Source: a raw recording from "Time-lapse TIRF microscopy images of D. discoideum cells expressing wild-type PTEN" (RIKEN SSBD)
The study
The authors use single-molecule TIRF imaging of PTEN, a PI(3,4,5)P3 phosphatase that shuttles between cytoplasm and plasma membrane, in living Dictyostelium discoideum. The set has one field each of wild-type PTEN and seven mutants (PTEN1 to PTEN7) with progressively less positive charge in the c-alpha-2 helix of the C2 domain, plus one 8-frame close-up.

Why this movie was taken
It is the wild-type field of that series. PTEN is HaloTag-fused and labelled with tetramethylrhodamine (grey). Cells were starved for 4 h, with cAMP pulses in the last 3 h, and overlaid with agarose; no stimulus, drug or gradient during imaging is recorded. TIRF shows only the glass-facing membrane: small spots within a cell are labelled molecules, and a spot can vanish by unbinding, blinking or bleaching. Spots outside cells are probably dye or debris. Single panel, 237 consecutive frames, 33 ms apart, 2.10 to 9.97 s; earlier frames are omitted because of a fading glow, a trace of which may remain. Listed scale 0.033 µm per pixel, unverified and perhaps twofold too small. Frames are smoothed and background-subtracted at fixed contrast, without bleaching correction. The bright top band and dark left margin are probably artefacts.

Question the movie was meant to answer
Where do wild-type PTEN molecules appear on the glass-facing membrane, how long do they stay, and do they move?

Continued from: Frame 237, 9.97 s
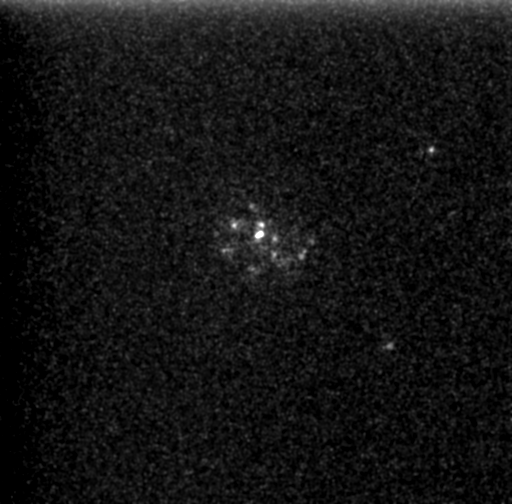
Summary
PTEN cycles between cytosol and plasma membrane, where it converts PI(3,4,5)P3 to PI(4,5)P2 and so opposes PI3-kinase. From other work, its N-terminal motif and C2 domain hold it there for about 0.2 s to several seconds (PMC6203803). Here, one cell's ventral membrane carried some fifteen to twenty PTEN spots at 2.10 s, brightest along one flank and in the interior. Two populations then shared the membrane. Many visits lasted 100–300 ms, while a slow core persisted: its uppermost site stayed lit from 2.83 to 6.20 s and vanished in one frame, and the two central sites stayed lit from 2.83 s until they merged at about 7.5 s. That pair drew together by 5.40 s, separated by 6.47 s and nearly touched at 7.20 s, as slow diffusion would produce. The lower corner emptied early, apart from returns at 3.00–3.23 s and, nearby, at 3.63–4.23 s. Several slow sites were lost by 8.20 s, signal gathered into a curved band at 8.70 s, and the band had dispersed by 9.04 s. At 9.97 s fewer spots remained, but new ones still appeared. Total signal fell by about 40%, probably partly through bleaching.

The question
The movie answers it largely in kind, less well in numbers. Where: PTEN binds unevenly across the ventral membrane, first along one flank (2.10–2.83 s) and later mainly near the centre (6.47 and 9.97 s). No marker or migration identifies that flank as the rear. How long: of the signals tracked from start to end and lasting at least three images, half were gone within about 0.3 s and roughly one in eight lasted over 1 s (for example 4.00–4.23, 4.60–4.67 and 6.64–7.77 s). A few lasted far longer: 3.4 s (2.83–6.20 s), about 5 s (2.83–7.87 s) and at least 3.6 s (6.34 s to the end). Dye loss shortens these times and replacement or tracking swaps distort them, so they are not binding times. Movement: long-lived sites wander slowly and independently of one another while the glass spots stay fixed. The three core sites diffuse at roughly 0.005 µm² per second at the listed scale, or about 0.02 if the scale is twofold too small, close to the slow states reported for *Dictyostelium* PTEN (0.01–0.04; PMC6203803, PMC3542079). Faster molecules would blur into haze.

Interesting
1. PTEN signal clustered and dispersed within about 0.7 s (8.30–9.04 s), more than doubling the central signal at its peak. This could be a short-lived lipid patch, closer local glass contact or chance. Confidence in the event is high, in any cause low. Imaging PTEN with PIP3 and PI(4,5)P2 sensors and a membrane marker, and comparing clustering with randomised positions, would test it.

2. Some sites held near-constant signal for three to five seconds and began or ended in one step (2.83, 6.20 and 6.34 s), as single molecules would. This fits the stable binding state described in other work, from which PTEN hardly dissociates (PMC3542079). Because the sites wander, dye on the glass is unlikely; repeated capture at one place is not excluded. Confidence in the persistence is high, in single stable molecules moderate. Sparser labelling and varied laser power would separate binding from bleaching.

3. PTEN signal withdrew from the lower corner (present at 2.10 s, absent by 4.47 s and not regained at 6.47 or 9.97 s), and the outermost sites on the two sides each crept inward, while the pointed corner was reoccupied. The cell may have retracted or lifted there, or binding may have fallen. Confidence is moderate. Reflection interference imaging with a membrane dye would show which.

